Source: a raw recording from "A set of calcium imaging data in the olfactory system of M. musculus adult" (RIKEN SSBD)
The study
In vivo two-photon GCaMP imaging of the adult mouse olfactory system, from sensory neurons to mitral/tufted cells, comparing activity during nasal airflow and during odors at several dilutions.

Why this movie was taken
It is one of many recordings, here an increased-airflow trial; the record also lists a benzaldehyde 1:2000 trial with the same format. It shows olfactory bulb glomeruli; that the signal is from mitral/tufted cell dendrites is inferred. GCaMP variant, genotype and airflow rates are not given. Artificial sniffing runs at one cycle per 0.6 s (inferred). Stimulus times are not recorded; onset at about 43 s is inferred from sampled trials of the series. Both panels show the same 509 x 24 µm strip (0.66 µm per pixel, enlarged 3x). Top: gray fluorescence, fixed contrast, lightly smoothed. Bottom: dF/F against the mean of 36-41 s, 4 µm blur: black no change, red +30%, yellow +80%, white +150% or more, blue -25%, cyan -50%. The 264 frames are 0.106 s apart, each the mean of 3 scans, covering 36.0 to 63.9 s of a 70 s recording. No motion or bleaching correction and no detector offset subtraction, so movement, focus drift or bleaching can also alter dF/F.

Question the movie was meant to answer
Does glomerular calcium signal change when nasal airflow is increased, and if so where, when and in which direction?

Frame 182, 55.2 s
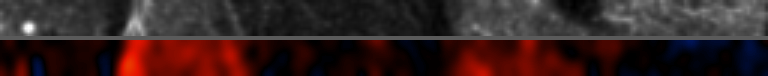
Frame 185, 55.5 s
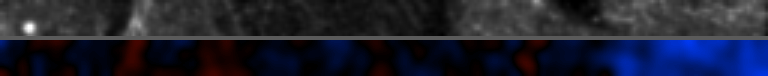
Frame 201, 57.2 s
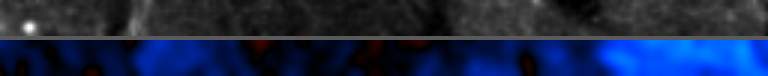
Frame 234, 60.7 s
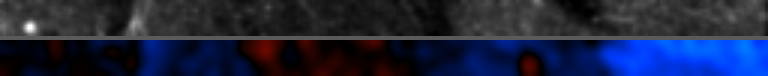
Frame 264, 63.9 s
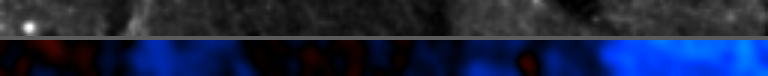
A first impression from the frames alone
The glomerulus with the largest airflow response falls to a flat, lasting low and nearly loses its sniff cycle. Frames and notes: this neuropil rose to about 80% above its mean at 44.4 s. After about 55.6 s it fell to 25-29% below and stayed there for at least 7 s. Its sniff swing shrank to about 2% (13% before the stimulus), while the other two glomeruli kept cycling, so air was still reaching the nose. Inference: an activity-dependent, glomerulus-specific suppression may outlast the airflow, such as receptor adaptation, presynaptic inhibition of sensory terminals, or long inhibition of the dendrites. The near-flat trace could also be GCaMP at its calcium floor, which would mean that at least a quarter of the resting signal was tonic calcium. Focus change is the main rival.

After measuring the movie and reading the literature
Airflow-excited glomerulus falls nearly silent when airflow drops
In one recording of a mouse's smell centre, the cell cluster that brightened most when airflow through the nose was raised later dropped well below its starting level and almost stopped following the sniffs, while its two active neighbours dipped less.

The cause is untested: one airflow trial, no flow trace, no reference dye. What follows separates what is seen from what is inferred.

Seen. When airflow rose near 43.5 s, three glomeruli brightened. The right-end one, G3, rose most and then declined most, reaching raw dF/F -0.03 by 52-55.5 s while the others stood at +0.10 and +0.07. At about 56 s it fell within roughly 1.3 s to -0.29 and was still -0.27 at 60-63.9 s. All 36 of 36 blocks in G3 took part. The gray panel gives -0.44, but it removes an unmeasured black level, so the true size is unknown.

The rhythm went with the level. G3 kept 0.19 of its sniff-locked amplitude, G2 0.54, G1 0.70. The first reader's contrast is right in degree, not in kind: 3 of 3 glomeruli undershoot. Nor is the low flat: it recovers at about 0.9% of F0 per second (gray), and a small cycle stays above noise and grows.

Focus is a poor explanation, though not excluded. A bright spot changed by 1%, G3 shifted by 0.02 px or less during the low, and its dim image resembled the dim image of the odor trial (r 0.87). Against that, its texture correlation did dip to 0.86. Averaging three scans cannot remove the cycle in one region only; the excerpt does hide the last 6 s.

A further measurement changes the emphasis. On the gray scale the final step was equal in G3 and G1 (-0.38 each). What set G3 apart was its larger decline beforehand, 0.90 against 0.48 and 0.40. Inferred: strong adaptation to high flow, unmasked when flow stepped back. The odor trial fits in part. G1, excited by benzaldehyde without adapting, did not undershoot (0 of 18 blocks); G3, suppressed during the odor, rebounded, but G2 did not. So a general off-suppression rule fails 0 of 1 there. A flow rate that fell below its starting value remains a serious rival, at about 25%.

Nearest in print, PMC13066794 reports that mitral/tufted glomeruli excited by odor are suppressed after it ends. Resting glomerular calcium is known to depend on nasal airflow (PMC13116878). The airflow version, with near-loss of the cycle in 1 of 3 glomeruli, was not found in what could be read; the likely source paper (Iwata et al. 2017) was not accessible. The observation is confirmed in one trial and is probably biological: a new case of a known kind.

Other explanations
1. Flow fell below its starting rate after the pulse (about 25%). For: 3/3 glomeruli dip and their cycles shrink; G1 and G3 fall by the same gray step. Against: G1 keeps 70% of its cycle, so air still pulses. Not excluded without a flow trace.
2. Focus shift or movement (about 5%). For: G3 texture correlation drops to 0.86 at 58-60 s; only 1 recording, no z-stack. Against: spot -1%; 36/36 blocks dim together; texture is back to 0.95 by 62-64 s while level is still about -0.40; the dim airflow image resembles the dim odor image (r 0.87) more than the odor baseline image (0.75), as expected of a shared dim state in one plane.
3. Lateral inhibition as main cause (about 5%). G3 can be suppressed, as the odor shows, but 0 of 2 other active glomeruli in this strip are excited during the low; glomeruli outside it are unseen.
4. Bleaching or laser drift (<1%): references steady, step-like fall, recovery under way.
5. Calcium floor: the odor-suppressed state is brighter (about 80 against 71 raw units), so any floor lies at or below the airflow low. If the low is calcium, at least a quarter of resting G3 light depends on activity.
Remainder: other causes.

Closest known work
Nearest opened: PMC13066794 (passages read). GCaMP6f two-photon imaging of mouse mitral/tufted glomerular dendrites; after odor offset ON-responding glomeruli are suppressed, those suppressed become active, for seconds. Same: likely cell type and compartment, and sign of the after-effect. Differs: odor, not airflow; no sniff-cycle loss seen in passages read. Left as possibly new: an after-low following raised airflow without a listed odor, with loss of most of the sniff cycle in 1 of 3 glomeruli.
PMC13116878 (passages read): basal glomerular calcium is reduced by nostril plugging and differs between glomeruli. Same: resting signal depends on airflow. Differs: ratiometric indicator, plugging, no flow pulse.
PMC3027679 (passages read): nasal flow rate changes spontaneous and odor-evoked mitral/tufted activity in rats. Differs: electrophysiology; no after-low seen.
PMC4585128 (opened, no match for undershoot or offset; abstract seen): habituation after 30 s odor reflects reduced sensory input. Differs: odor.
PMC11908152 (passages read): excitation and suppression in mitral/tufted glomeruli grow together; odor only.
PMC8474650 (opened, no match). PMC4672005 (opened, no after-low in passages). PMC3761593 (odor afterimage, cited) not in the open collection.

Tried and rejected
- Drift, bleaching, saturation, repeated frames: none explains the low. Focus: unlikely, not excluded.
- 'Only this glomerulus': rejected, 3/3 undershoot.
- 'Flat' and 'no cycle left': rejected, slow recovery and a small cycle above off-frequency noise.
- 'The final drop is largest in G3': not supported on the gray scale, G1 falls equally. In raw dF/F it is larger in G3 (-0.26 against -0.19 and -0.13), but raw values include an unequal black level.
- 'Excited glomeruli always undershoot': rejected, G1 in the odor trial does not.
- Fixed floor in both trials: rejected, the odor-suppressed state is brighter.
- -45% as the true size: rejected as display-dependent.
- First registration failed on an argument error and was rerun.
- Processing: each frame averages 3 scans (0.106 s against a 0.6 s cycle), equally throughout, so it cannot remove the cycle only in G3 after 56 s. The excerpt hides 0-36 s and the last 6 s, so slower drift and full recovery are untested. The 36-41 s reference sets zero; the drop from plateau does not depend on its choice.

